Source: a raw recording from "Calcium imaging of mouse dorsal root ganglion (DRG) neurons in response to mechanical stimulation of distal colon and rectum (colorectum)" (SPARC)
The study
Mouse colorectum, spinal nerves and dorsal root ganglia (DRG, T12 to S1) are kept alive ex vivo, still connected. The colorectum is distended, sheared by fluid flow or perfused with chemicals while ganglia are imaged, to characterise colorectal sensory neurons and map where they lie.

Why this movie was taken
One of many recordings across ganglia, mice and stimuli, not chosen for what it shows. L6 DRG of a male mouse, 25.8 weeks, saline group; the stimulus, read from the file name, is mucosal shear (fluid flow along the colorectal lining). VGLUT2 neurons express GCaMP6f, brighter when calcium rises. Only a small share of a ganglion's neurons serve the colon. Top: widefield fluorescence, reduced in size. Bottom: same field, aligned, showing each spot's rise over baseline relative to its surroundings (black none, white 4%), lightly smoothed; it hides field-wide changes, and movement, focus shifts, debris or dust can light it up. 175 frames, 0 to 34.8 s, one in 12 kept, so brief events may be missed. The record's frame rate and pixel size do not fit this file; scale and stimulus onset are unrecorded.

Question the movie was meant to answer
Do any neurons in this ganglion change calcium during mucosal shear, and if so which, where and when?

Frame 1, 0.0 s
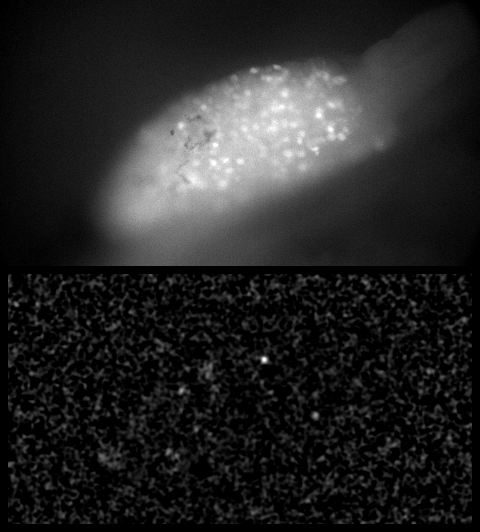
This L6 dorsal root ganglion holds the cell bodies of sensory neurons, packed under a connective capsule and still joined to their nerve, seen leaving one end. Each pseudounipolar neuron has one process that splits, with one branch running to peripheral tissue and the other to the spinal cord. In colonic afferents, flow along the mucosa can deform the endings and open mechanosensitive channels. If spikes reach the soma, voltage-gated calcium channels open and GCaMP6f brightens, then fades over hundreds of milliseconds or longer as calcium is cleared. Shear is the test here, and only a few somata should belong to colonic afferents.

At this moment most visible neurons are near their baseline: dozens of round somata glow, but that reflects indicator level, resting calcium and depth, not firing. One compact, soma-sized spot in the upper middle of the ganglion stands well above its surroundings. It does not match a conspicuously bright resting cell, so it is probably a dim neuron with raised calcium. Weaker spots, two of them over bright somata, could be small calcium rises or slight movement or focus change. With stimulus onset unknown, the candidate neuron could be spontaneously active or already responding; its time course should help show whether this is a calcium transient.

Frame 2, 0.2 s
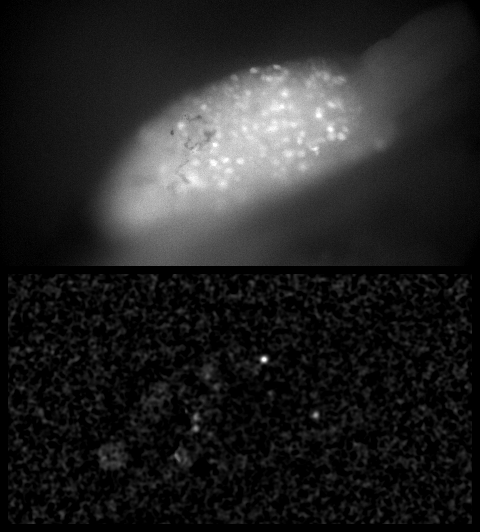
The candidate neuron in the upper middle of the ganglion keeps its calcium signal: its soma-sized spot is as strong as before and has not moved. A single-spike GCaMP6f transient usually begins to fade over a few hundred milliseconds, so 0.2 s cannot separate a slow decay from calcium sustained by repeated spikes. A second, weaker spot also persists, over an irregular bright structure near the lower edge, where a slight shift could produce the same signal.

Elsewhere, recruitment of neurons is not convincing. The weak rise over a bright soma beside the dark branching strands has faded, while two small spots have appeared below it. They could be brief calcium rises in neighbouring neurons, but they lie close to those strands, probably vessels or pigment, where a small movement changes local brightness. A streaky spot farther down and a broad patch toward the ganglion's far end also look more like movement or focus change than single somata.

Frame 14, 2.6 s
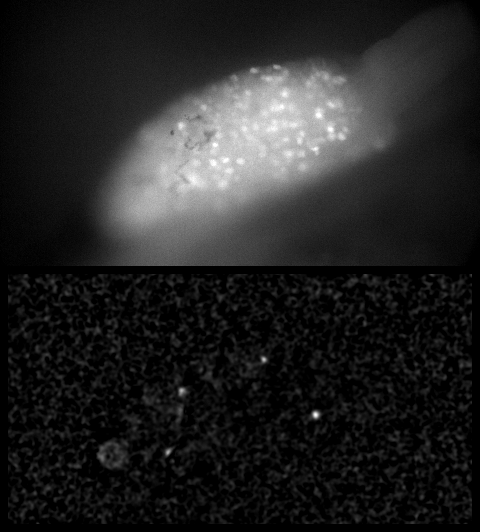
The candidate neuron in the upper middle of the ganglion is losing its calcium signal: its spot stays strong for about the first second, then shrinks and dims without moving, though it is still above baseline. That is too slow for a typical single-spike GCaMP6f transient. It better fits calcium being pumped and buffered away after a burst, or firing that is tapering off, although a slow focus drift could also dim a small spot.

The irregular bright structure near the lower edge goes the other way, brightening unevenly. Repeated spiking in a neuron there is possible, but its waxing and waning does not exclude movement.

Beside the dark strands, the paired spots vanish by 2.6 s while the bright soma above them lights up again, as at the start. This abrupt exchange along the strand edges favours a small tissue shift over neurons firing in turn. The broad, ring-like patch toward the far end persists, far larger than a soma, so probably an out-of-focus object.

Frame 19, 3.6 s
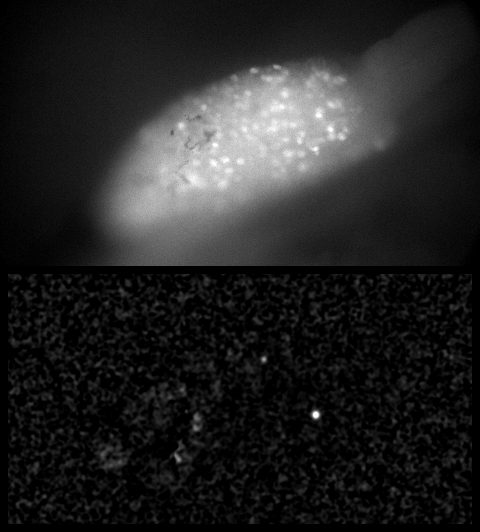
The neuron, or cluster, behind the irregular bright structure near the lower edge is now the strongest candidate for rising calcium. Its compact, soma-sized spot strengthens, mostly after 3.0 s, and stays in place. A rise over several hundred milliseconds is slow for one spike, so probably repeated spikes are adding calcium faster than the soma clears it. The upper-middle neuron shows a slight rebound at 2.8 to 3.0 s and then fades again, as expected if its firing has slowed or stopped and calcium is being cleared. With opposite trends over the interval, the two do not appear to share one sustained drive.

Along the dark strands, the bright soma's signal drops out by about 3.2 to 3.4 s as the paired spots return and the streak below changes shape. This reversal strengthens the case for back-and-forth tissue movement. The lower-edge signal is present on both sides of the switch, and its centre stays put, so the shift alone does not readily explain it. Its sharpest step, however, falls at the same moment, so a small movement contribution over this sharp-edged structure is not excluded. The ring-like patch weakens.

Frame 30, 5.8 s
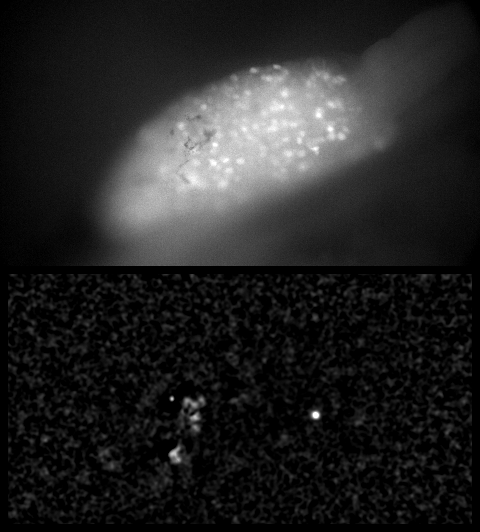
The upper-middle neuron is nearing baseline: its spot shrinks through 4.4 s but still shows weakly at 5.6 to 5.8 s. A decline over roughly six seconds, with a time constant near 3 s, suits slow calcium clearance after a burst, or firing that tapered off, though focus drift remains possible. Its onset came before the recording, so it cannot be tied to shear.

The lower-edge neuron, or cluster, keeps a strong signal in place but not a level one: it falls by about a third around 4.4 to 4.8 s and then climbs to its highest value yet, about 8% over baseline, by 5.8 s. If this is calcium, successive bursts of spikes are probably adding to a load that is only partly cleared between them. The display's 4% ceiling makes this look like a plateau.

By 5.8 s the strand region lights up abruptly, but the strands themselves have changed shape, and a sharp new spot sits where a dark speck has faded. The whole ganglion also jolts at this moment, by a few hundredths of a soma's width. This is probably dark material shifting or refocusing over the neurons, uncovering some and shading others, not recruitment. Because the jolt alone is so small, the material itself has probably moved, perhaps lying loose on the surface.

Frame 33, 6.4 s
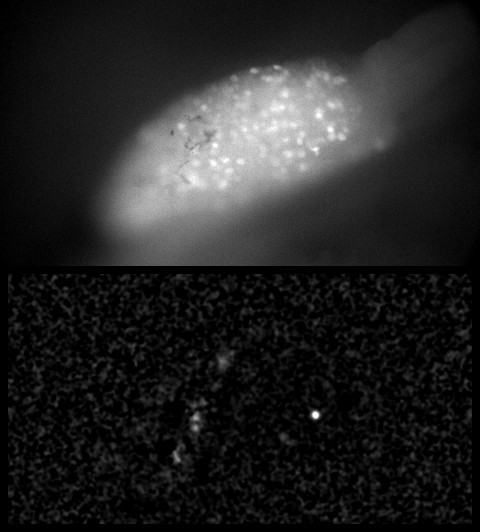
A new neuron may be starting to fire in the upper part of the ganglion, between the dark strands and the capsule edge. A soft patch there is barely above noise at 6.2 s and clear at 6.4 s. A rise within a few hundred milliseconds suits GCaMP6f following calcium entry during spikes. No conspicuous resting soma marks the site, so this would probably be a dim or deeper neuron, its light blurred by overlying tissue. One clear frame is not proof; a real transient should persist briefly and then decay in place. Near the lower edge, a fainter rise over a resting soma lasts from 6.0 s but remains close to noise.

The lower-edge neuron, or cluster, holds its plateau, as sustained spiking would, though a static offset remains possible.

Around the strands, the signal drops between 6.0 and 6.2 s as the dark speck returns and its sharp spot disappears. This reversal supports shifting dark material, not calcium clearance in several neurons at once.

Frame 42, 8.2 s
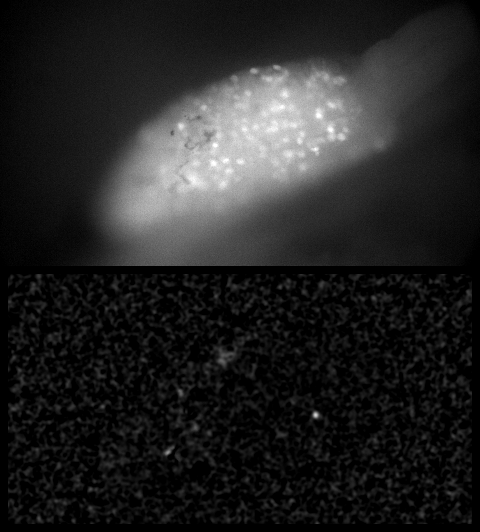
The new upper-ganglion neuron now passes part of the test I set. Its signal strengthens to a peak around 6.8 to 7.0 s, then fades while staying in place, and remains weakly above noise at 8.2 s. A rise over a few hundred milliseconds followed by a slower fall suits a short burst of spikes and then calcium clearance. The soft, spreading outline suggests a deeper soma or a few adjacent cells, though a focus change remains possible.

The lower-edge neuron, or cluster, is clearing its calcium: its fluorescence falls from the start of this interval and has halved by 8.2 s, although the display's ceiling hides the fall until about 7 s. Its firing has probably slowed enough for clearance to exceed calcium entry. This decline weakens the static-offset explanation, but not slow movement or refocusing; against those, a compact spot at this site also rises and falls in a separate distension recording of this ganglion. The fainter rise in its neighbour is soon lost in noise.

Beside the strands, a resting soma lights up weakly from 6.8 to 7.2 s. By 8.2 s the strands and surrounding signals have rearranged again, so shifting dark material remains likelier there than firing.

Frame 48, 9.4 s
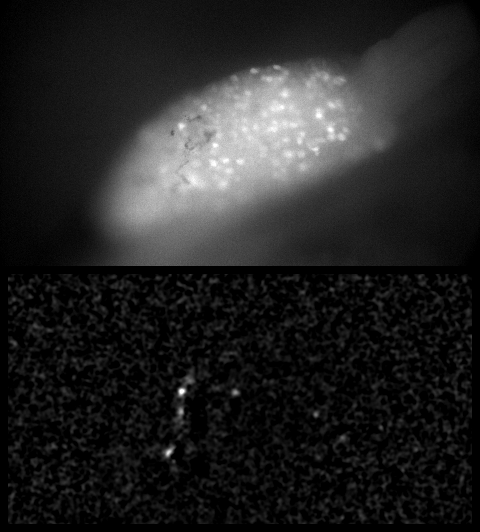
A neuron between the dark strands and the ganglion's centre is probably beginning to fire: a compact, soma-sized calcium signal is faint at 9.2 s and clear at 9.4 s. A rise over a few hundred milliseconds suits GCaMP6f following spikes. It lies about five soma widths from the first fading neuron, so this is a different cell. It needs to persist and then decay in place.

The lower-edge neuron, or cluster, keeps losing signal and is now weak, as expected if firing has slowed or stopped and calcium is being cleared.

The upper-ganglion site fades by about 9.0 s, while a second soft patch lights closer to the upper strand at 8.4 to 8.8 s and a third beside that strand by 9.2 s. This could be blurred material drifting, but each patch keeps its own place, and signals rise at these same sites in other recordings of the ganglion. Deeper, out-of-focus neurons active at different times are therefore at least as likely. Along the strands, a resting soma and the spots below it brighten together after 8.4 s while the adjacent strip darkens, again favouring shifting dark material over recruitment.

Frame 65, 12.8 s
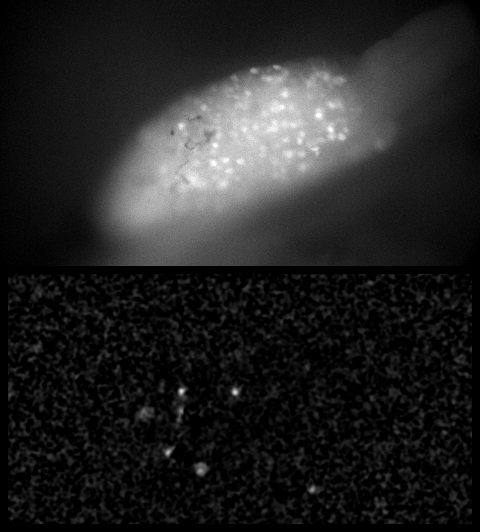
The neuron between the dark strands and the ganglion's centre completes the rise and begins the fall I was looking for. Its calcium signal builds from 9.4 s to a peak of about 8% near 10.8 s, then fades without moving, though it is still clear at 12.8 s. A climb lasting over a second is too long for one spike, so it probably fired a burst or train, and calcium clearance is now outpacing entry. This is the most convincing neuron so far, but without the stimulus onset it cannot be attributed to shear.

The lower-edge neuron, or cluster, is nearly back in the noise by about 11.2 s, with only a faint trace afterwards. Nearby, a compact spot slides steadily away and ends beyond the ganglion's edge; a soma cannot do that, so it is probably drifting debris.

A round, faintly ring-like spot near the ganglion's lower margin rises from about 11.4 s, levels off by 12.4 s and holds its place. It is about twice as wide as the other candidates, as a soma out of focus would be. In recordings of this ganglion focused at another depth, a sharp soma-sized signal comes and goes at this site, so a neuron lying off the present focal plane has probably begun firing. The strand-side signals persist with small fluctuations, giving no new evidence of firing.

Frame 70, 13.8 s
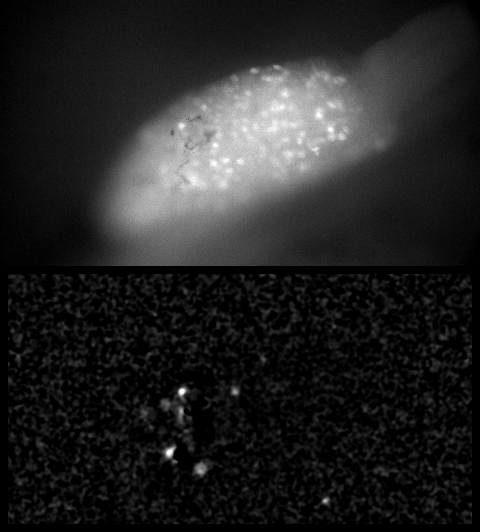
The best-supported neuron, between the dark strands and the ganglion's centre, is still clearing calcium. After a slight rebound around 13.0 to 13.2 s, its spot dims in place, so its calcium has now been falling overall for nearly three seconds from its peak. That suits a burst that has ended or is tapering off, with extrusion and buffering outpacing calcium entry and perhaps a few late spikes.

The round spot near the lower margin stays fixed and almost steady while the debris beyond the ganglion's edge keeps drifting outward. An out-of-focus neuron firing repeatedly could hold such a plateau, with entry balancing clearance; a particle lodged on the surface could also do so, but would not explain the sharp, changing signal seen at this site at another focal depth.

In the upper middle of the ganglion, a faint spot rises at 13.4 to 13.8 s at the site of the neuron that began the recording with raised calcium. It may be starting to fire again, though the signal is still weak.

Along the strands, the resting soma and the spot at the lower strand brighten together while adjoining areas darken, and a soft patch appears near the dark speck. These paired gains and losses again fit dark material shifting over the neurons rather than coordinated firing.

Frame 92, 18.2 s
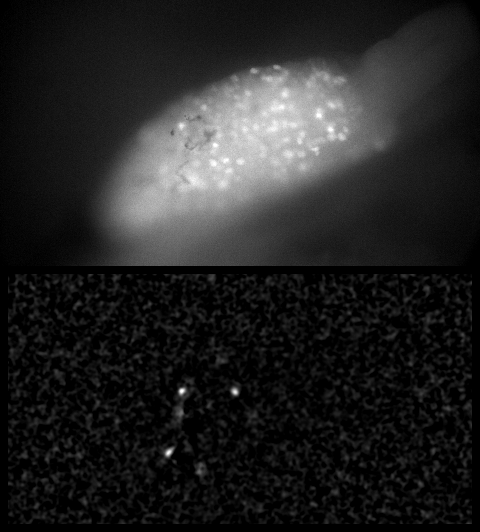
The best-supported neuron, between the dark strands and the ganglion's centre, has probably fired again. Its signal stays lower but above baseline until about 16.0 s, rises to a brief peak at 16.6 s, dips at 17.4 s and is strong again at 18.2 s, all at the same site. Repeated rises suit separate spike bursts, each adding calcium before the last load is fully cleared. The strand-side signals also dip around 17.0 to 17.2 s, so movement or focus may contribute to that dip. Without the stimulus onset, this could be a shear response or ongoing activity.

The round spot near the lower margin holds until about 16.0 s, then fades in place. That decay favours a deeper, blurred neuron that has slowed its firing, although slow refocusing could look similar.

The neuron that began the recording with raised calcium has a second, smaller transient: its faint spot in the upper middle of the ganglion peaks near 15.4 s at just under 3% and fades by about 17.6 s. The gradual rise and fall at one site suit a few spikes followed by clearance. The soft patch beside the strands comes and goes without soma-like definition, and the strand-edge signals still track the shifting dark material.

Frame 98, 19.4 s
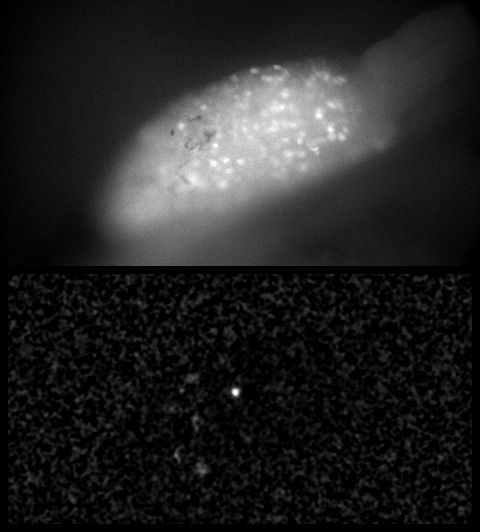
The best-supported neuron, between the dark strands and the ganglion's centre, is still gaining calcium or holding it high. Its soma-sized signal strengthens slightly through about 19.0 s and stays strong and fixed at 19.4 s. This has now lasted more than a second with no sign of decay, so it probably keeps firing, with calcium entry matching or exceeding clearance; the 4% ceiling could hide a further climb.

The strand-side signals separate from it. The resting soma, the patch below it and the spot at the lower strand all fall together between about 18.8 and 19.4 s, leaving faint fragments at neighbouring strand edges. Dark material sliding back explains that joint loss better than three cells clearing calcium in step. Because the neuron holds while they collapse, the same movement is unlikely to produce its signal.

A soft patch near the lower margin persists weakly, too blurred to assign to one soma.

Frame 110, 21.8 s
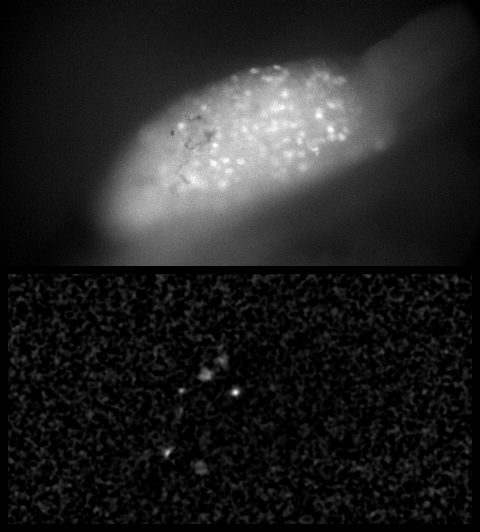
The best-supported neuron, between the dark strands and the ganglion's centre, has probably passed its second calcium peak. Its signal is highest, about 8%, near 19.4 to 19.8 s, then settles at a lower level and remains well above baseline at 21.8 s. Its firing has probably slowed, with calcium entry now roughly balancing extrusion and buffering.

Between this neuron and the upper strand, a second signal builds from 20.0 s, is strongest around 20.8 to 21.2 s and then eases without moving. It overlies or adjoins a resting soma. A patch nearer the strand fades as this one grows, and another appears toward the capsule by 21.8 s. The handover could suggest blurred material drifting past, but each patch holds its own position, and signals rise at these sites in other recordings of the ganglion, where the second is a sharp, soma-sized spot. A burst in an out-of-focus neuron is therefore the better explanation for the second signal, while the fainter two remain uncertain.

The lower-strand spot flickers, nearly vanishing at 21.2 to 21.4 s and re-forming by 21.8 s, too abruptly for a soma clearing and regaining calcium. The soft lower-margin patch stays weak.

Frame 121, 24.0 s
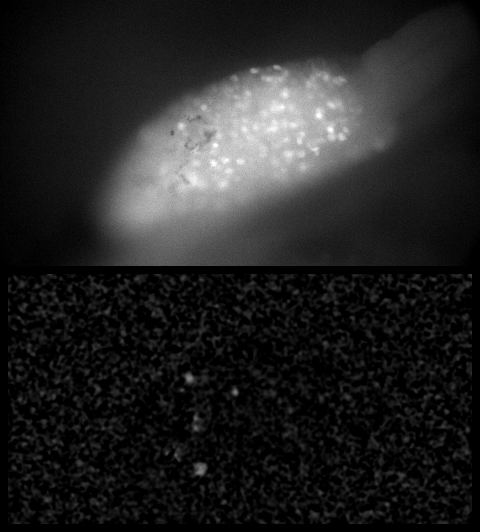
The best-supported neuron, between the dark strands and the ganglion's centre, has probably stopped or sharply slowed its second bout of firing. Its calcium holds at a lower plateau until about 23.0 s and then falls by roughly half by 24.0 s, in place. The rate of fall, about 2.5% per second, is close to that of its first decline, so the same clearance machinery is probably at work after both bouts.

The soft patch near the lower margin strengthens unevenly in place from 22.6 s. Renewed firing in a deeper, out-of-focus neuron is the likelier reading, since a sharp signal comes and goes at this site at another focal depth, but a focus change is not excluded.

Above the strands, the patch between the upper strand and the best-supported neuron fades in place by about 23.4 s, as a cleared calcium load would. Another brightens beside the upper strand by 24.0 s, at a site that has lit and dimmed before; it could be a blurred neuron, but its outline is too soft to be sure. The lower-strand spot splits into paired streaks, which still fits shifting dark material.

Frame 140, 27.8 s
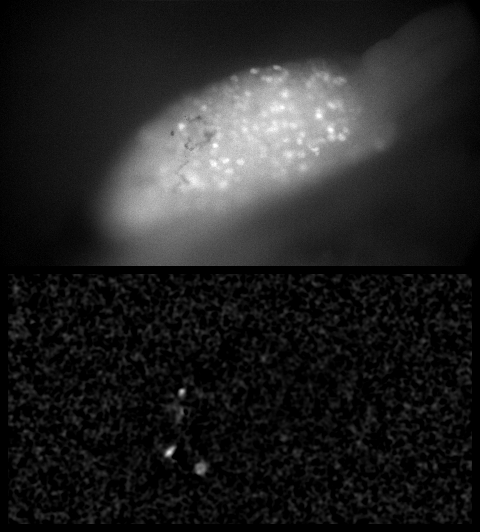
The best-supported neuron, between the dark strands and the ganglion's centre, finishes clearing its second calcium load. Its weak remaining signal sinks into noise between about 26.0 and 27.0 s and does not return by 27.8 s. Two separate rises, each decaying at the same fixed site, fit two bouts of firing, but without a stimulus onset neither can be tied to shear.

The soft patch near the lower margin is now a rounder, steady spot, holding its place throughout and slightly ring-like at 27.8 s. An out-of-focus neuron firing repeatedly could hold calcium this high, and defocus could itself give the ring. A sharp signal turns on and off at this site when the ganglion is imaged at another depth, which favours a neuron over a lodged particle.

Along the strands, the paired spots weaken at 26.0 s and vanish at 27.8 s, just when the lower-strand streak becomes a compact spot; at 27.8 s the resting soma also brightens. The last switch comes as the whole ganglion begins a small jolt, so movement of tissue and dark material again explains it better than neurons firing in alternation.

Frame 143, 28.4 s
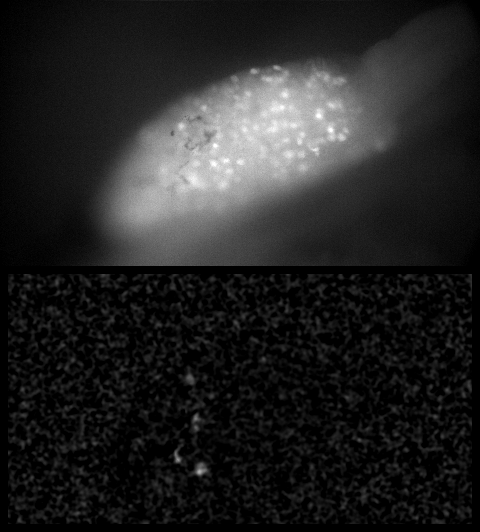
The neuron near the lower margin keeps its signal in place while the strand-side signals collapse, so the strands' movement does not readily explain it. Continued spiking could hold calcium at this level, with entry balancing clearance. Its brightness becomes slightly uneven from 28.2 s.

The ganglion as a whole completes a small jolt by about 28.0 s, roughly a twentieth of a soma's width, and stays displaced. Between 28.0 and 28.4 s the resting soma beside the strands, the patch below it and the lower-strand spot almost vanish together, and the paired spots and a curved streak replace them. Three somata would be unlikely to clear calcium in step so quickly; the strands change shape and the resting soma itself looks dimmer, so the jolt has probably let dark material slide back over it.

In the upper middle of the ganglion, a faint spot at the site of the neuron that faded early in the recording is clearest at 28.0 to 28.2 s and weaker by 28.4 s. It could be a small calcium rise in that cell, but its onset coincides with the jolt, so movement is not excluded.

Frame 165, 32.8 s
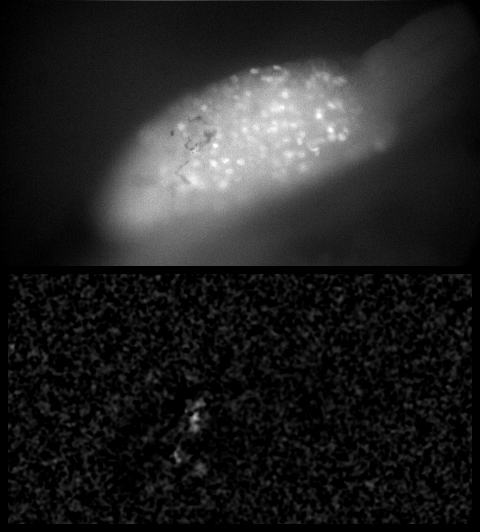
The neuron in the upper middle of the ganglion probably had another small calcium transient. The faint spot is compact and fixed at the site that faded early in the recording, clear at 29.2 s, weaker at 29.8 s, visible again at 30.6 s and nearly gone by 31.4 s. A few spikes spread over a couple of seconds could add calcium intermittently before it is cleared. The signal is weak, at two to three percent, but it decays while the ganglion stays displaced, so the earlier jolt alone does not account for it. No link to shear is established.

The lower-margin neuron dims in place from 28.4 s and is nearly lost by 30.6 s, the decay I wanted, then returns weakly and ring-like at 32.0 s. The patch by the upper strand is also faint at 30.8 s and back by 32.0 s, so some shared focus change is possible. But the lower-margin decline is smooth over two seconds, while the paired strand spots strengthen during it and the upper patch peaks within it. Clearance after firing slows, followed by renewed firing, is the better fit.

Along the strands, the paired spots enlarge and become irregular by 32.8 s, again fitting shifting dark material.

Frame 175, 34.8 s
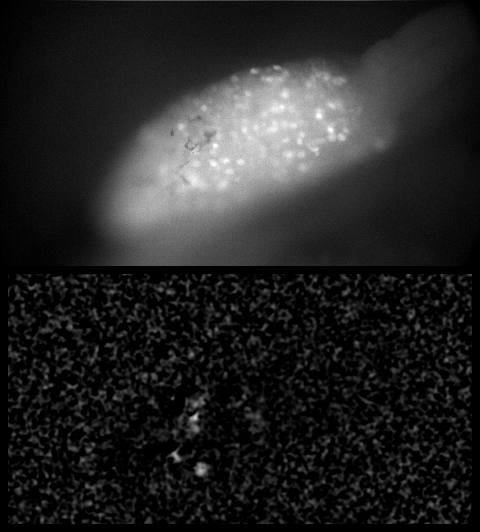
The neuron near the lower margin, blurred by lying off the focal plane, probably fires again. Its spot is faint at 32.8 s, builds in place to a strong, rounded peak around 34.2 to 34.4 s and is still strong at 34.8 s. A rise lasting over a second suits repeated spikes adding calcium faster than the soma clears it. The strand signals also strengthen after 33.4 s while the strip beside them darkens, so shared movement or refocusing is not fully excluded, and the recording ends before any decay.

Between the strands and the ganglion's centre, a diffuse patch emerges from about 34.2 s. It could be a deep neuron beginning to fire, but it lacks a soma's outline, and noise is higher in the last frame.

Overall, a few neurons probably changed calcium, most convincingly the one with two separate bouts between the strands and the centre. Most somata showed no detectable local response, and without the stimulus onset none of this activity can be attributed to shear.

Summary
This L6 ganglion holds sensory somata whose axons join peripheral tissue to the spinal cord. Spikes reaching a soma open calcium channels and GCaMP6f brightens; extrusion and buffering then dim it. Most somata showed no detectable local change over 34.8 s.

An upper-middle neuron began with raised calcium and cleared it by about 6 s, then had two weaker transients at the same site, at 13.4-17.6 s and about 28-31 s.

A neuron or cluster near the lower edge rose unevenly to about 8% by 6 s, then declined until about 11-13 s. The best-supported neuron, between the dark strands and the centre, rose at 9.4 s, peaked near 10.8 s and faded, rose again from about 16 s with a dip at 17.4 s, peaked near 19.6 s and held a lower plateau until 23.0 s before clearing by about 27 s. It lies about five soma widths from the first neuron.

The lower-margin signal rose from 11.4 s, then waned and returned. It is twice as wide as the others, but recordings of this ganglion at another focal depth show a sharp, changing spot there, so it is probably an out-of-focus neuron. Soft patches above the strands held fixed sites that are also active in other recordings, so some may be blurred neurons. Signals along the strands, including a bright resting soma beside them, mostly followed shifting dark material.

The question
Partly. A few neurons probably changed calcium. The strongest case is the neuron between the strands and the centre, with two rises and falls at one fixed site (9.4-14 s and 16-27 s). The upper-middle neuron, the lower-edge neuron or cluster and the lower-margin neuron are likely. They are less secure because the first began before recording and one later transient starts with a jolt of the ganglion, the second overlies a sharp-edged structure, and the third is out of focus.

The movie cannot show that shear caused any of this, because stimulus onset is unknown and nothing identifies colonic afferents. In a similar preparation, about 47% of L6 colorectal afferents responded to luminal shear flow, and a transient was scored when signal rose 3% within 200 ms [PMC6513768]. No main candidate rose that fast between kept frames, but only one frame in 12 is kept and the labelled times are nominal. Compact signals also appear in distension recordings of this ganglion, so they are not specific to shear. Field-wide changes are hidden, and brief transients could be missed.

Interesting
1. One neuron apparently fired two bouts, the second lasting longer, with similar rates of decline afterwards. This could reflect an afferent following changing flow, or intrinsic bursting. I am fairly confident of two calcium rises, but not of their cause. Test: repeat timed shear with no-flow controls, then block nerve conduction between colon and ganglion.

2. The candidate neurons peaked at different times, and some sites were active in other recordings: the lower-edge site under distension, the lower-margin site under both shear and distension. They may have different thresholds or adaptation, be muscular-mucosal afferents that respond to both stimuli, or be active without any stimulus. Confidence is low with so few cells. Test: retrogradely label colonic neurons and compare responses to timed shear, distension and rest.

3. The dark strands repeatedly changed arrangement, twice together with a jolt of the whole ganglion (near 5.8 and 28.0 s) of about a twentieth of a soma's width or less. They could be vessels with residual blood cells moving inside, or pigment on a shifting surface. I am confident of the rearrangement, but not of its identity. Test: label vessels with lectin, image haemoglobin absorption at full frame rate, and stop bath flow.

